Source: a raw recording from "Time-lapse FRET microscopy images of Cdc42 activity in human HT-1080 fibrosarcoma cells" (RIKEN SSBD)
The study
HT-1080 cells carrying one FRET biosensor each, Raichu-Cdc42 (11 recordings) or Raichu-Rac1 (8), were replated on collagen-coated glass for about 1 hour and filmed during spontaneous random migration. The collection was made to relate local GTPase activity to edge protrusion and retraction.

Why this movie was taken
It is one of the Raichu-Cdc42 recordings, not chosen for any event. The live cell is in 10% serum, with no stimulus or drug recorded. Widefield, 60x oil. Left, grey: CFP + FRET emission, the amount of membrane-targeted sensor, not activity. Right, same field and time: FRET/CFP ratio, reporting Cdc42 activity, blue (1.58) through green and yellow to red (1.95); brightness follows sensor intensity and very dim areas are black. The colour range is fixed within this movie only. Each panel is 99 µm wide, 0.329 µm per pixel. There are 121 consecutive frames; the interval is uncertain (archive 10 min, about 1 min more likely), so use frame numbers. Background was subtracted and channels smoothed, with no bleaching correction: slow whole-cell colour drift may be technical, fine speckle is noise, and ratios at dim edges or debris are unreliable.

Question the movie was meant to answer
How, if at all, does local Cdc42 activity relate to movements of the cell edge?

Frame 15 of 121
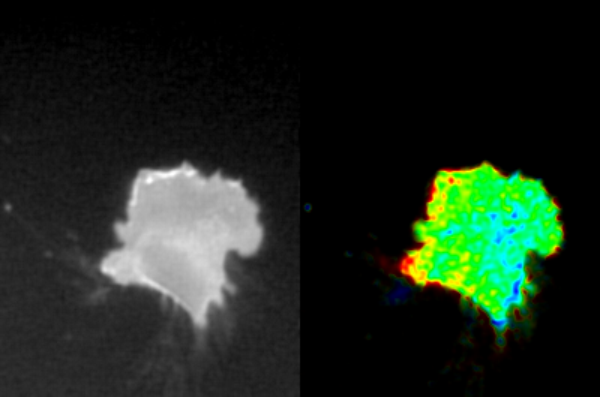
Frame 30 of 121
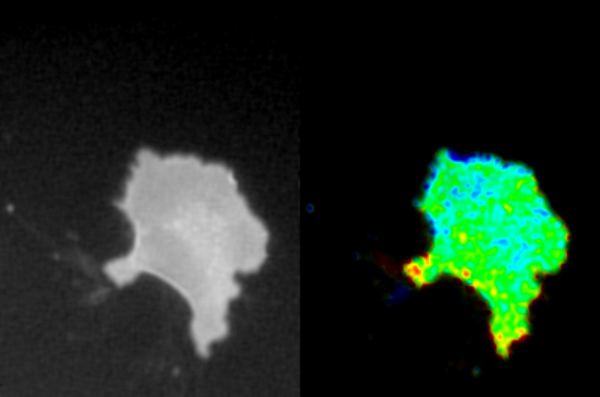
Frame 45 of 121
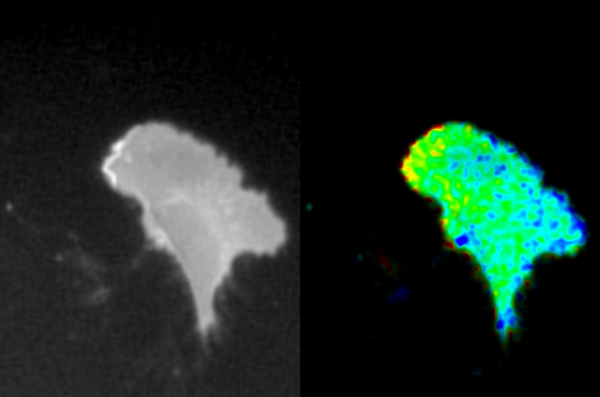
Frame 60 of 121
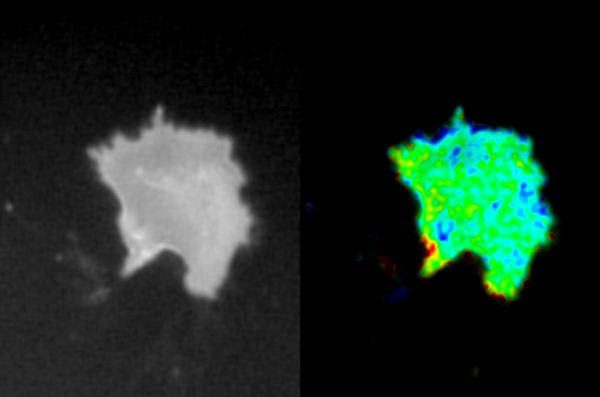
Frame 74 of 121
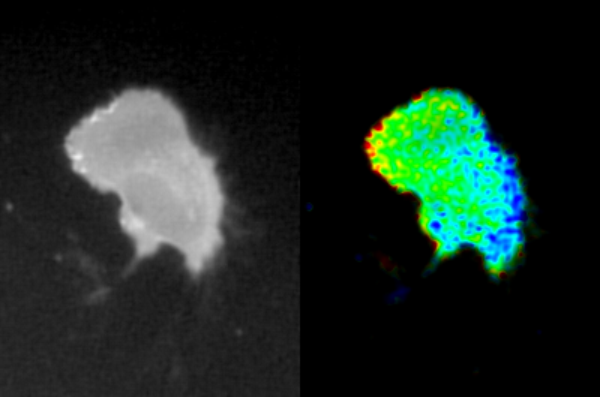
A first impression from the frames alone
Each large collapse seems to coincide with a new ruffling or protrusive burst at a distant edge. Seen: the lower-right lobe has collapsed by 13 and a sensor-rich top rim is present at 14-15. The left lobe collapses at 37 as the upper-left rim brightens (37-38). The upper-right corner is pulled in at 69-72 as the upper-left corner jumps (68-74). The tail shortens at 84-89 as the top advances and folds. The tail lets go at 98-101; the left rim is fairly smooth at 97 and strongly ruffled at 100. The notes describe these events separately. Inference: freed membrane or a drop in tension, or released GTPase regulators, could feed the next front. The causal order could be the reverse, because left-edge Cdc42 activity was already rising at 96, before the tail release. Chance pairing is possible in a cell that is always moving.

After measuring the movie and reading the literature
Cell edge collapse coincides with protrusion elsewhere
In four of four crawling cancer cells, when one side pulls in the opposite side tends to be pushing out at about the same time; no extra push follows the collapse, although distant ruffling is slightly brighter a few frames later, and whether the collapse causes anything was not tested.

What could not be tested comes first. Nothing here perturbs a cell or measures tension, no Rac1 cell was available, and four of eleven Cdc42 cells were measured. The causal claim is therefore open. The specific prediction of a new protrusive burst after collapse failed in four of four cells.

The first reader proposed that each large collapse coincides with a new distant burst of ruffling or protrusion. All five named collapses are visible. I outlined each cell, split its rim into sectors and measured area gained, area lost and bright rim area per frame.

The coincidence is real in four of four cells. Around the eight largest local retractions the opposite side gains more area than time-shifted controls (pooled +51%, p=0.001). It survives thresholds of 40-60%, and jitter correction changes little in the main movie.

The word 'new' is not supported for protrusion. Distant gain is no higher after collapse than before it (pooled -15%, p=0.95). At frames 37, 72 and 84-89 the distant edge was already advancing. In addition, 88% of random frames have a strong distant protrusion or bright arc nearby, so five selected pairings carry little weight. The order is mixed: distant gain peaks before loss in 16 of 32 events and after it in 13.

Ruffling is less clear, and it speaks partly against my reading. Distant rim brightness is higher after loss than before it in all four cells (p=0.04, 0.04, 0.11, 0.04, uncorrected). Much of this is brightness lagging protrusion in the same place. With that removed, a small residue remains in this cell (p=0.04) and marginally in cell06 (p=0.07), not in cells 02 or 03. Rim brightness in a widefield image also reflects thickness, so this is a lead, not a result.

The simplest account is that a crawling cell protrudes on one side while it retracts on another. Travelling waves of gain and loss are visible in two of four cells; area is fairly steady only in the main cell. Front pull on the rear may contribute here, since gain leads loss, but in cells 06 and 03 whole-cell gain follows loss. Distant Cdc42 ratio is also raised around losses, but the ratio peaks 0-1 frames after local protrusion in every cell, so a separate signal is not shown.

The nearest paper I opened, PMC4669460, already states that local protrusion is accompanied by retraction of the remaining rim, possibly through volume conservation, and that protrusion propagates laterally. Long-range inhibition by membrane tension is established in neutrophils (PMC4900667). What is left is the event alignment, the missing burst and a faint delayed ruffling.

Verdict: the coincidence is genuine in four of four cells, ordinary and partly in the source paper; the trigger is untested.

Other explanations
1) Collapse triggers distant ruffling or protrusion (freed membrane, lower tension). For: delayed distant brightening, same sign in 4/4 cells, residue in 1/4 at p<0.05; gain after loss in cell06 and cell03. Against: no rise in distant gain after collapse, 0/4; residue absent in cell02; untested by perturbation. About 15%.
2) Front advance pulls the rear in. For: in cell05 distant gain peaks before loss in 5/8 events and whole-cell gain leads by 1 frame (r 0.45, null 0.20; 0.30 at lag -1 after jitter correction in frames 40-121). Against: order is opposite in cell06 and cell03. About 20% as a contributor in cell05; overlaps the best explanation.
3) Released GTPase regulators. Distant Cdc42 ratio is raised around losses in 4/4 cells (peak r 0.11-0.37 at 90-180 degrees), but the ratio peaks 0-1 frames after local gain in 4/4 (r 0.53-0.78), so it may only follow protrusion. It was not regressed out, so it is not excluded. Under 5%.
4) Chance pairing. Adequate for the five picked events (88% of random frames qualify); rejected for the general coincidence in 4/4 cells.
5) Artefact of imaging or analysis. Frame-to-frame jitter (sd 0.2 px, max 0.6) leaves the gain-loss correlation similar in cell05 frames 40-121; not checked in the other movies. Thresholds of 40, 50 and 60% agree. Under 5%. Projection: this is one widefield plane with no averaging over frames, and all 121 frames were used. Brightness adds out-of-focus thickness, so a bright rim may be a fold, a thicker edge or more sensor, and it is scaled to the cell interior; sampling between frames can hide order below one frame. This could contribute to the brightness result, not readily to the outline result.

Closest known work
Nearest: PMC4669460 (opened, in part): same cell line and sensor; local protrusion with retraction elsewhere, attributed to volume conservation, plus lateral waves. Left as new: only the alignment on collapse events, the absence of a following burst of advance, and a weak delayed distant rim brightening (4/4 same sign, residue p<0.05 in 1/4).
PMC4900667 (opened, passages): protrusion raises membrane tension, a long-range inhibitor of actin assembly; lowering tension gives uniform activation. The proposed mechanism, in neutrophils, by perturbation; no tension was measured here.
PMC7380942 (opened, passages): front-to-rear GTPase waves precede rear retraction in MDA-MB-231 cells; opposite order to the proposed trigger, RhoA/Rac1 not Cdc42.
PMC3086868 (opened, passages): keratocytes of constant area with travelling protrusion waves; same kinematic class, other cell.
PMC3914813 (opened, passages): model of transient lamellipodia excited by noise; bursts need no collapse.
PMC6863396 (opened, passages): low rear tension drives rear retraction in 3D; tension acting at the rear.
PMC7463699 (opened, passages): failed tail retraction stops and reverses the front; no timing test.
PMC10724141 (abstract only): local protrusion-retraction cycles with Rac then Rho.
Classic 'retraction-induced spreading' in fibroblasts: from memory, a lead only; one search and one guessed id found no open copy.

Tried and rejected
- Whole-cell cross-correlations: order differs between cells.
- First debris-jitter estimate from a faint dot was noise-limited (sd 2-3 px); replaced by template and subpixel registration.
- 35% threshold took in retraction fibres in cell02 and cell03. Outlines at 50% were redrawn and follow the cell body; a little fibre base remains in cell02 and cell03 by eye. 40-60% thresholds give the same pattern.
- 5, 8 or 12 events per cell: coincidence above control in 4/4 at 8 and 12; at 5, cell06 is p=0.06. Leaving out the early frames of cell05 leaves it at p=0.001. No burst in any setting.
- Event-aligned distant brightness near the event: none in cell05 (p=0.39) or cell06 (0.49), present in cell02 (0.001) and cell03 (0.03). My first report leaned on this and understated the lagged correlations now given from checks.
- Distant Cdc42 ratio as a separate signal: not separable from local protrusion.
- One run failed on an unsupported argument, repeated as a check.
- Search budget ran out, so absence of a closer paper is not established.

